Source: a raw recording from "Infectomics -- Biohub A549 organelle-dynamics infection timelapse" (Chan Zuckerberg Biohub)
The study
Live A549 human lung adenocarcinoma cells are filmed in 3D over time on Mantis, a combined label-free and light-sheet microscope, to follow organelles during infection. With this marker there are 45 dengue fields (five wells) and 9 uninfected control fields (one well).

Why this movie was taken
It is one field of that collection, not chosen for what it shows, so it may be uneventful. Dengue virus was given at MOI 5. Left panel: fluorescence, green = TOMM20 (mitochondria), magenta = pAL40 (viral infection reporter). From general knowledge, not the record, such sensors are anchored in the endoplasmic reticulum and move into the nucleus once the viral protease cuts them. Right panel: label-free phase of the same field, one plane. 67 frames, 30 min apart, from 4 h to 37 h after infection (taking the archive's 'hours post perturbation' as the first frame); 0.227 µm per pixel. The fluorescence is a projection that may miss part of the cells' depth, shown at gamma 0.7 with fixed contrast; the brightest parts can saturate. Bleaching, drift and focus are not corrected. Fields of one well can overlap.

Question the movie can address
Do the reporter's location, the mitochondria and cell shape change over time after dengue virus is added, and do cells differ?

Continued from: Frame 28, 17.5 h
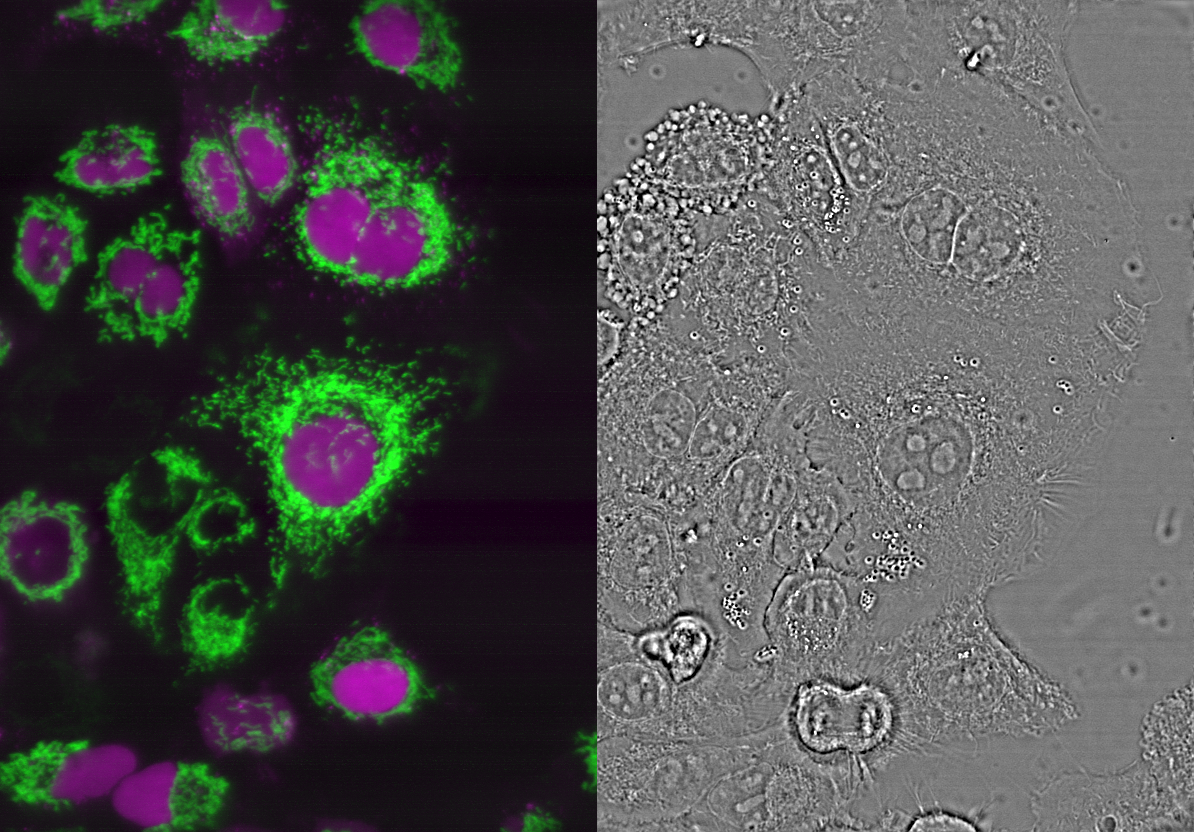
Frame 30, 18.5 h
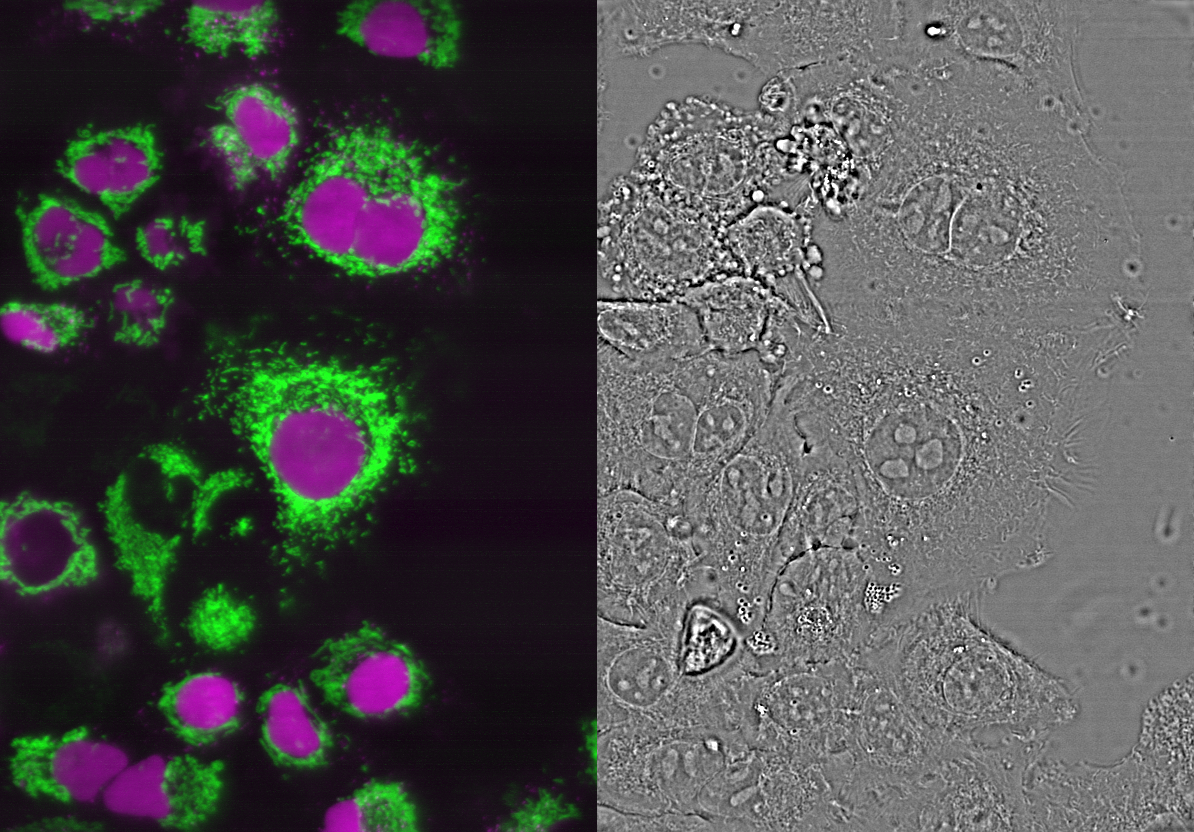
Probable protease activity still does not stop division, but one reporter-positive cell now looks to be dying. In the closely paired cells beside the binucleate cell, probably the earlier upper daughters, the left member is intact at 18.0 h. By 18.5 h it is a dense, blebbed clump with its nuclear pAL40 lost and TOMM20 reduced to a blurred mass. The irregular blebbing favours apoptosis-like collapse over mitosis, though infection as the cause is unproven. Its partner keeps a reporter-filled nucleus.

Below the upper-left daughters, a cell with a two-lobed reporter signal rounds up at 18.0 h around dark, chromosome-like material, its pAL40 dispersing, and becomes two small cells by 18.5 h; their dim nuclei are probably just beginning to re-import reporter. The left-hand cell of the lower pair finished dividing by 18.0 h, and its daughters already have bright nuclei, so refilling is quick.

The upper-left daughters still carry round bodies along their margins, somewhat fewer than at 17.5 h, but their nuclei stay filled and their mitochondria threadlike, so three hours of blebbing has not led to death. The central and binucleate cells retain nuclear reporter and extensive mitochondria, while the left-edge cell stays dim.

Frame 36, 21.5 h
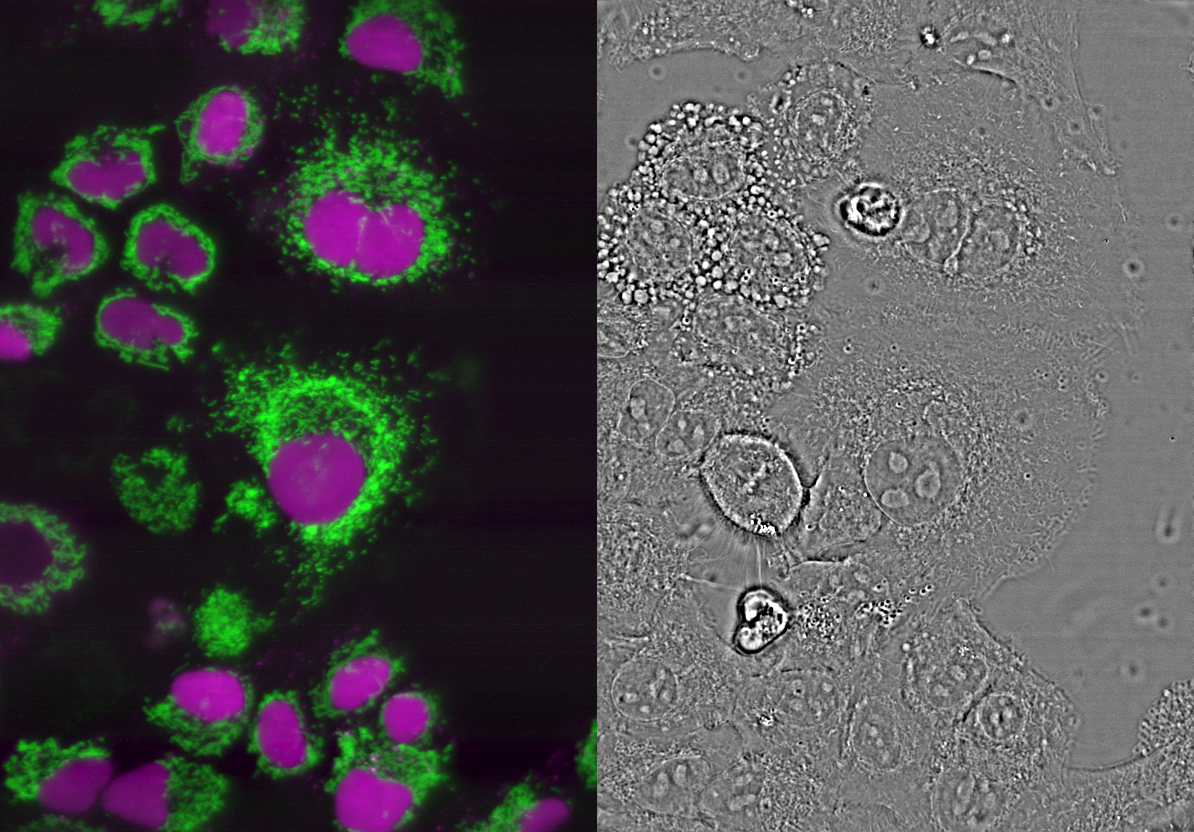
Protease-positive cells go on dividing while other cells show cytoplasmic and surface changes. The right-hand cell of the lower pair releases nuclear pAL40 throughout its cytoplasm at 19.0 h, pinches at 19.5 h, and is two daughters with reporter-filled nuclei by 20.0 h, again suggesting rapid re-import of already cleaved reporter. The two small upper-left daughters from 18.5 h refill more gradually. A reporter-poor cell rounds at 21.5 h around bar-like material, probably chromosomes, and its mitochondria disperse from a compact wedge: likely mitosis.

The upper-left group now carries conspicuous round bodies, densest around three cells. The newest daughters, whose mother was nearly free of them at 17.5 h, gained theirs by 19.0 h, as the first pair did after dividing, so leaving mitosis seems to trigger the change. These may be persistent blebs or vesicles, perhaps from stress, but intact nuclei and TOMM20 networks argue against death. Sparser bodies of this kind also occur on some uninfected cells, so infection need not be the cause.

The central cell's mitochondria shift into an arc, leaving a sparser zone beside its nucleus. Expanding ER or viral membranes could displace them, as could ordinary nuclear movement. The dead cell condenses into a compact remnant while its partner respreads. The left-edge nucleus remains dim.

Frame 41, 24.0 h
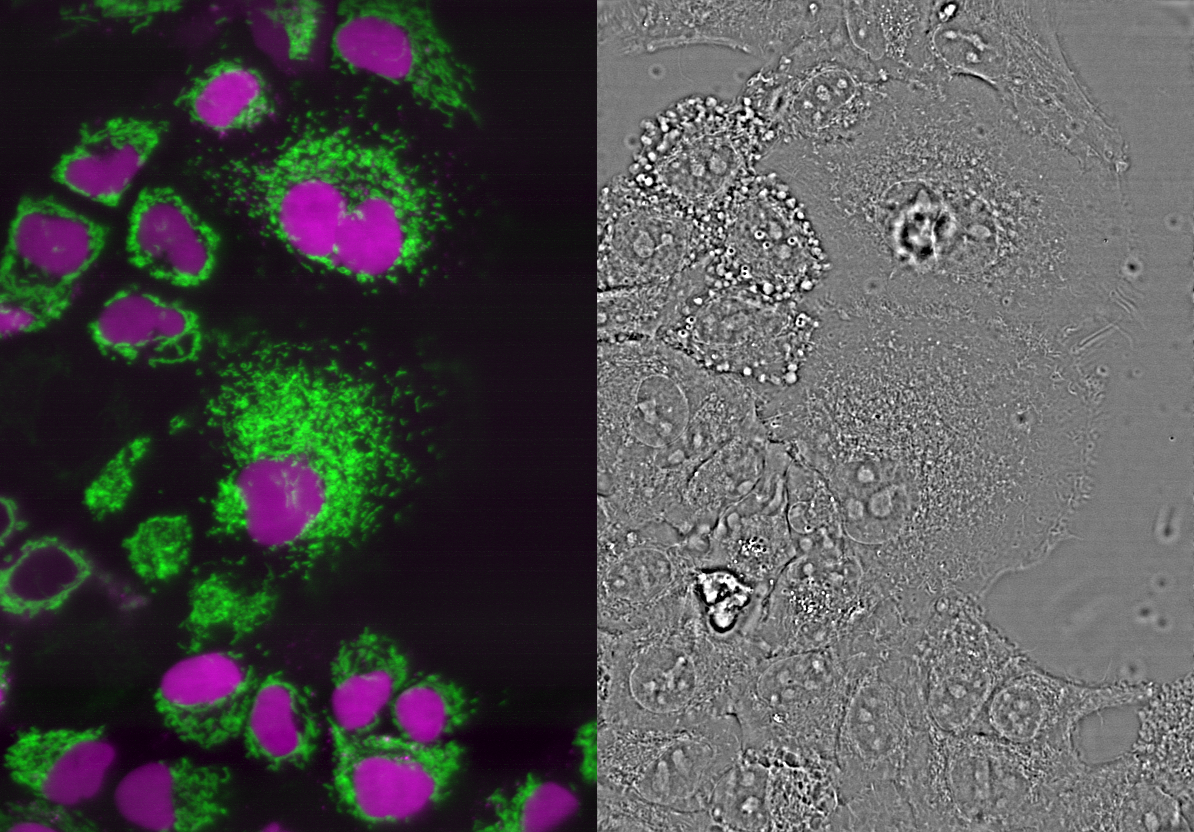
Division continues even in cells with little reporter, while some strong reporters show cytoplasmic stress. The reporter-poor cell splits by 22.0 h, confirming mitosis. The dim left-edge cell rounds at 22.0 h and leaves two flattening daughters by 22.5 h. Their nuclei stay dim, so little cleaved pAL40 seems available to re-import, through weak infection, low expression or both.

The central cell's mitochondria refill the sparse zone and spread as short rods as its nucleus shifts away. That weakens my suggestion of a lasting displacement by viral membranes and favours transport with nuclear movement.

A lower-left cell develops a coarse, vacuole-like cytoplasm on its mitochondrial side from about 22.0 h, yet keeps its nuclear reporter and TOMM20. Swollen ER, endosomes or lipid droplets could look like this. The upper-left group keeps its surface bodies, now more conspicuous on the lower member, with nuclei intact.

The dead remnant moves over the binucleate cell's nuclear region, perhaps riding on it or being engulfed; a projection and one phase plane cannot decide.

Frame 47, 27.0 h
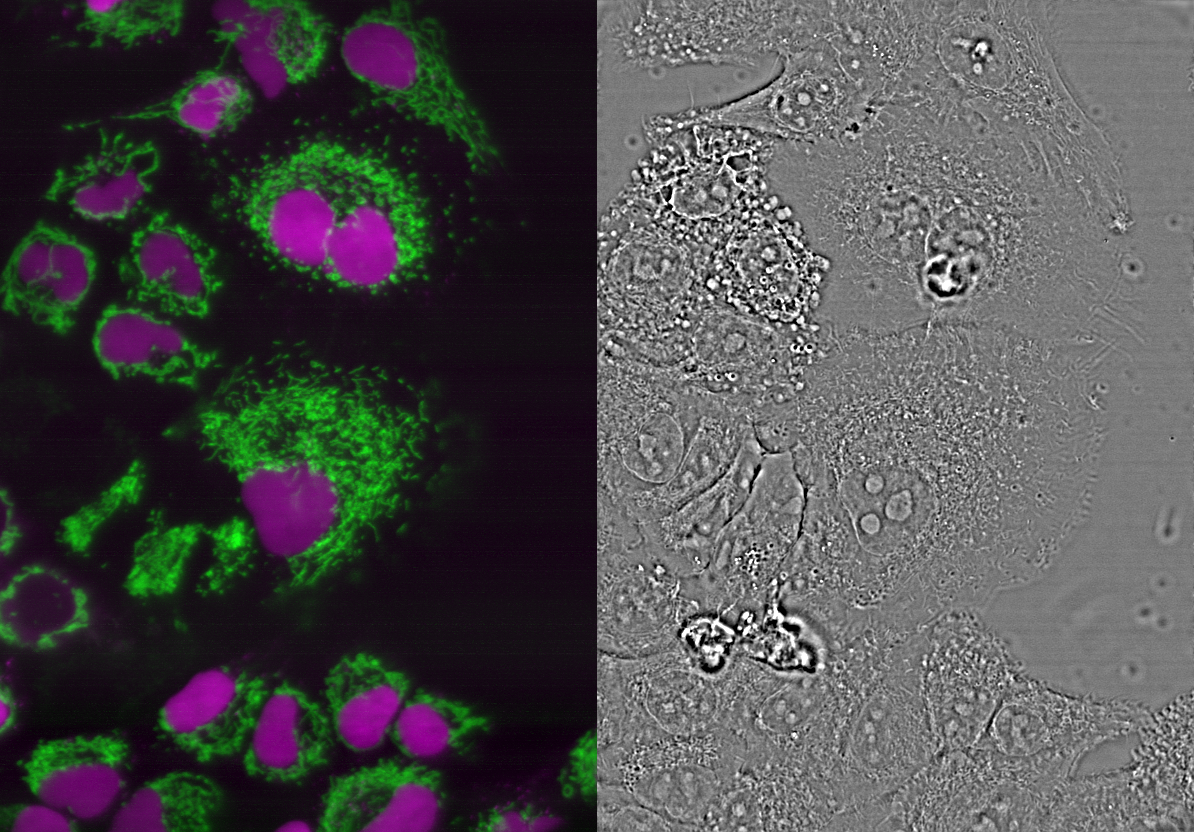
A cell with little detectable pAL40 is now dying, so death isn't limited to strong reporters. The lowest of the reporter-poor cells, below the central cell, shrinks and turns granular by 24.5 h. Its TOMM20 compacts, blurs at 25.0 h and is almost gone by 26.0 h, leaving a refractile, irregular corpse and no daughters. This suggests apoptosis with later membrane failure; without reporter its infection status is unknown.

In the upper-left group, round bodies now crowd the cell bodies as well as their margins. The uppermost member's reporter-filled nucleus has become a bent cap and its mitochondria thin loops, probably pushed aside by swollen vacuoles or by contraction. It hasn't lost either marker, so this is stress rather than proven death. The lower-left cell's coarse cytoplasm has cleared, so that change was reversible.

The central cell keeps its nuclear pAL40 while its mitochondria look longer, possibly through fusion, which argues against virus-driven fragmentation. The remnant on the binucleate cell shifts to one nucleus's edge; engulfment remains unresolved.

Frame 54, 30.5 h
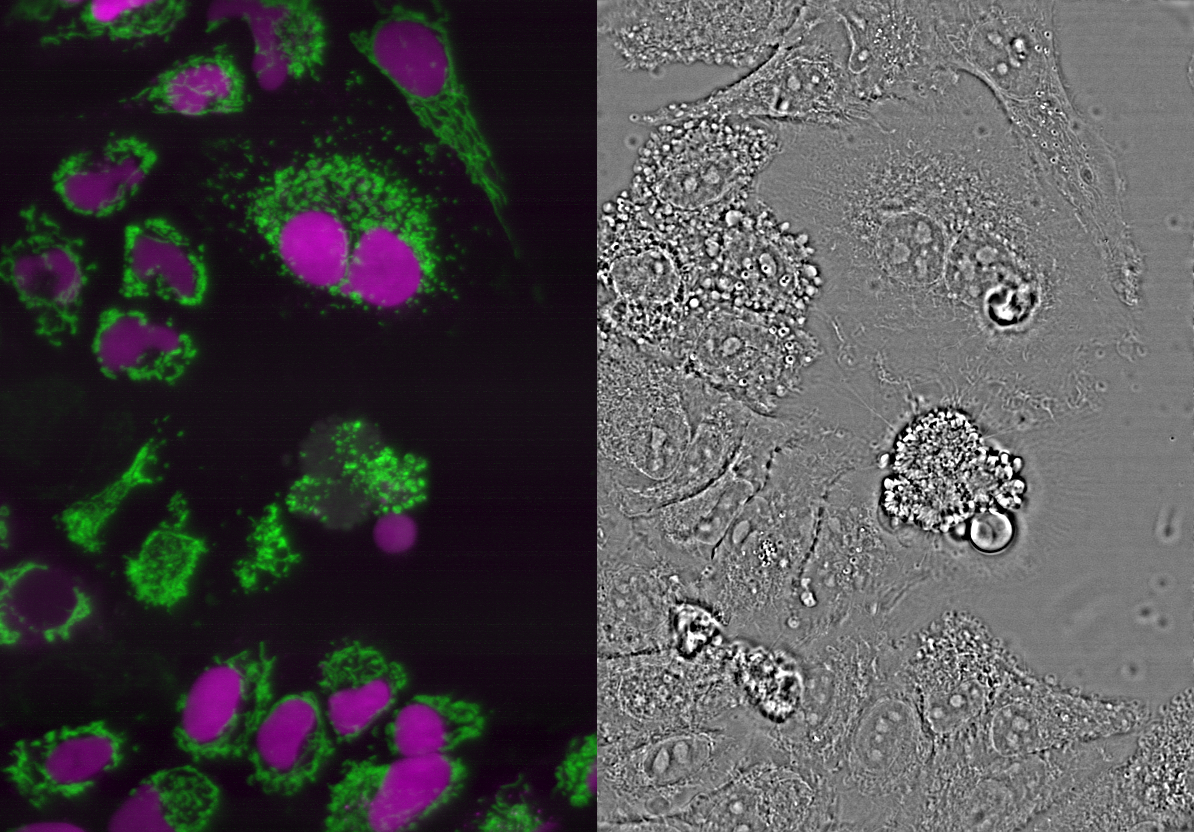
The central cell, one of the early probable protease responders, dies abruptly after about 20 h with reporter in its nucleus. It was still flat at 29.5 h, with nuclear pAL40 and long TOMM20 threads. By 30.0 h it has collapsed into a granular, blebbed mass, the nuclear signal is reduced to a small patch, and the mitochondria are sparse fragments. At 30.5 h pAL40 fills a smooth sphere budding from the corpse, perhaps a nuclear fragment or a swollen bleb. Heavy blebbing, with no chromosome plates or daughters, argues against mitosis and suggests apoptosis, perhaps with secondary swelling. In other A549 work dengue protease cuts mitofusins and impairs mitochondrial fusion [PMC4696832], yet this cell's mitochondria fragment only with the collapse, so here fragmentation may follow commitment to death. Infection remains a plausible, unproven cause.

Most upper-left cells remain covered in round bodies yet keep nuclear reporter and mitochondria; the uppermost's bent nucleus has partly filled out, so that deformation was reversible. The group's left member changes differently: from 29.5 h a foam of vacuoles gathers around its nucleus, its nuclear reporter dims and its mitochondria thin out. The binucleate cell keeps strong nuclear pAL40, so reporter level alone does not predict when a cell dies.

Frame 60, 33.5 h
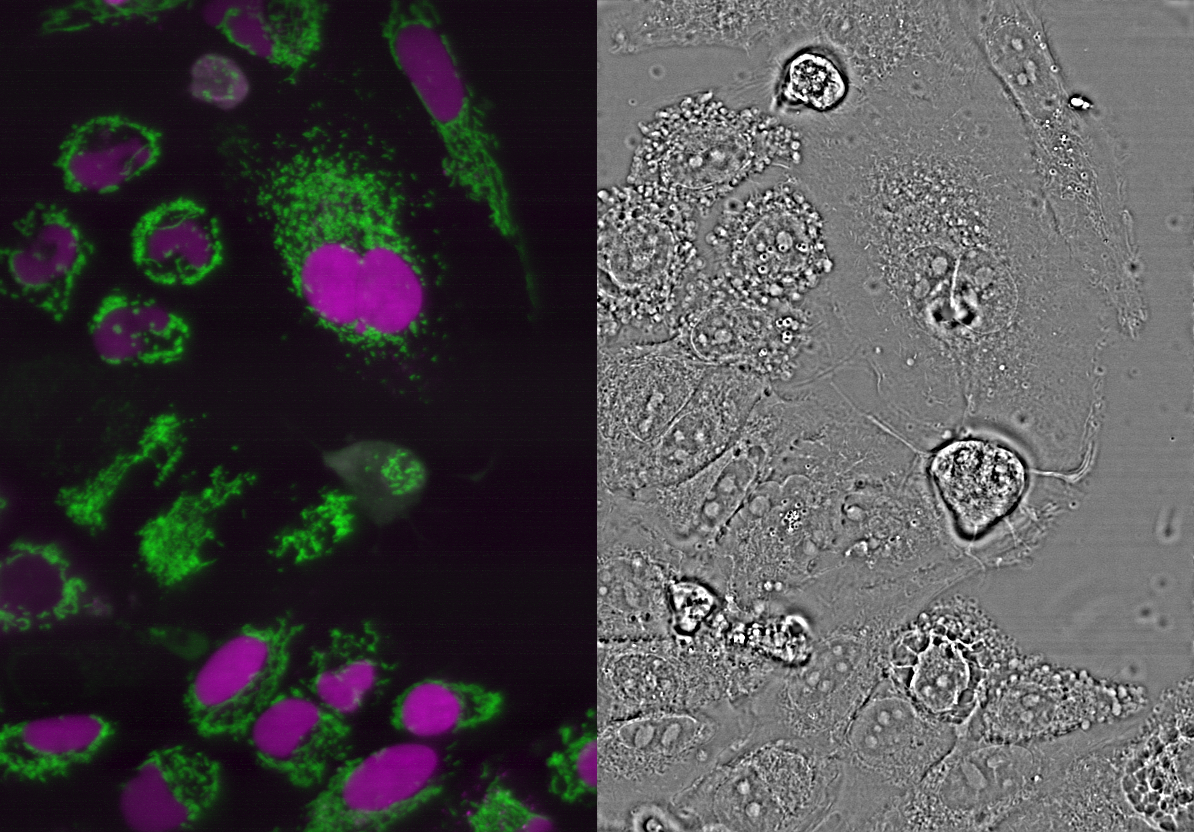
Death now reaches another probable protease responder, while vacuolation becomes severe in others. The small upper cell is still attached at 32.0 h, with its nuclear pAL40 already patchy; by 32.5 h it is a detached-looking, blebbed ball, and by 33.5 h a smooth body with dim, mixed pAL40 and TOMM20. No daughters appear, so apoptosis-like death fits best.

The dead central cell loses its heavy blebs by 31.5 h. The pAL40 sphere merges back into the corpse outline and fades away by about 33.0 h, probably as membranes fail or the protein is degraded, while punctate TOMM20 persists. Thin strands tie the corpse to its surroundings by 33.5 h.

In the lower group, one cell becomes coarse from 30.5 to 31.0 h and then fills with large vacuoles around its nucleus; its nuclear reporter becomes compact and angular and its mitochondria sparse, as if displaced. The right-edge cell vacuolates too. Swollen ER or endosomes could cause this.

The left member of the upper-left group vacuolates most at 31.5 to 32.5 h, its nucleus dimming among scattered mitochondria, but by 33.5 h the vacuoles have shrunk and the nuclear reporter stands out again, so the change is reversible. That group pulls apart, and mitochondria in its lowest member break into dots. The binucleate cell's nuclei press together where the remnant, now smaller, sits; digestion after engulfment is possible.

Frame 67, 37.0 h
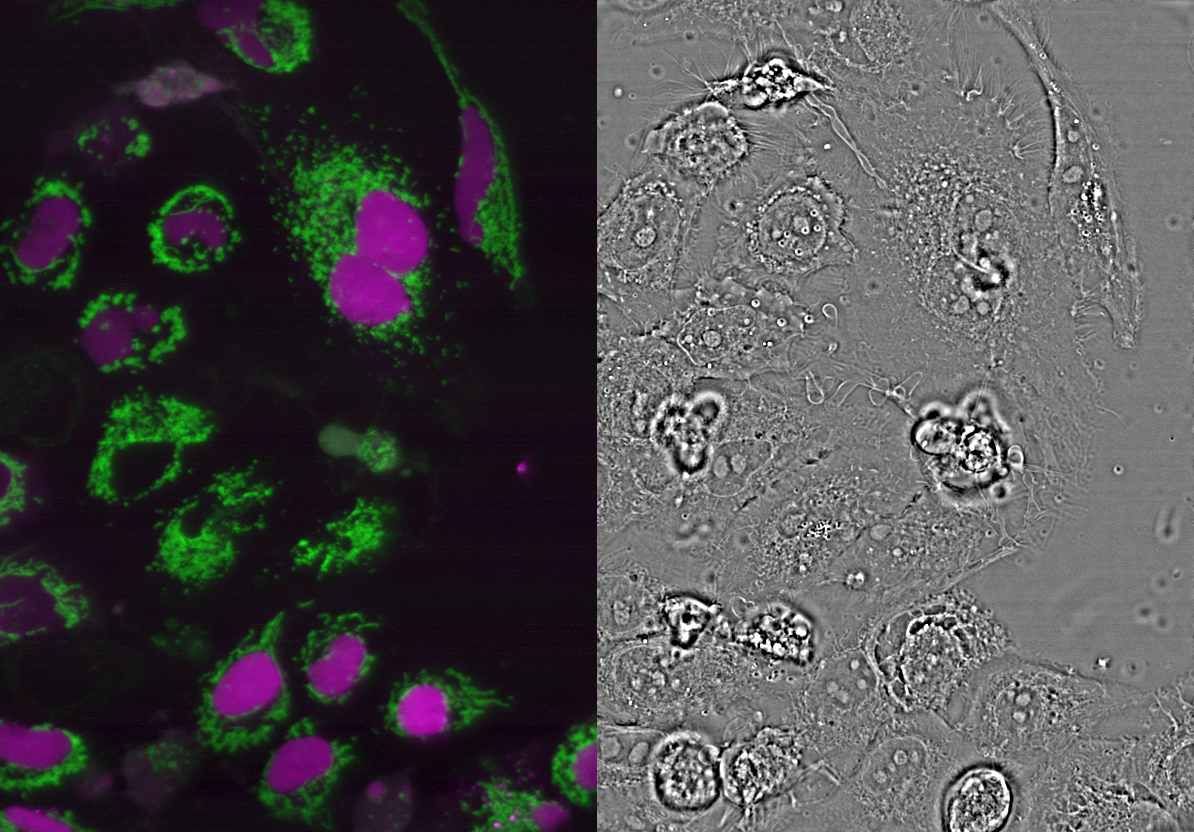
Death now spreads through the field, while some stressed survivors recover. At the lower-left edge a cell collapses by 34.0 h into a blebbed mass whose pAL40 breaks into several round fragments. In the lower group, the large bottom cell keeps a full reporter-positive nucleus at 34.5 h, but by 35.0 h it is a blebbed mass with a small pAL40 patch; by 37.0 h it is a smooth, faint sphere. The cell to its left rounds at 35.0 h and loses its nuclear pAL40. None leaves visible daughters, so apoptosis-like death fits best. A nearly unlabelled cell also collapses at 34.0 h, its infection status unknown.

Recovery is uneven. The left upper-left cell has lost its vacuoles and regained nuclear reporter, and most of that group loses its round bodies. In the vacuolated lower cell the nucleus rounds out and some mitochondria return, yet large vacuoles still surround it at 37.0 h. The uppermost upper-left cell instead contracts on retraction fibres, its nuclear reporter dimming from 36.5 h; mitosis or death remains possible.

The collapsed small upper cell changes from a ball to a tapered body with thin processes from 34.0 h, but its reporter and TOMM20 stay diffuse and no nucleus re-forms. The dead central cell carries similar strands, so these are probably tethers rather than signs of revival. The binucleate cell keeps both bright nuclei and many mitochondria.

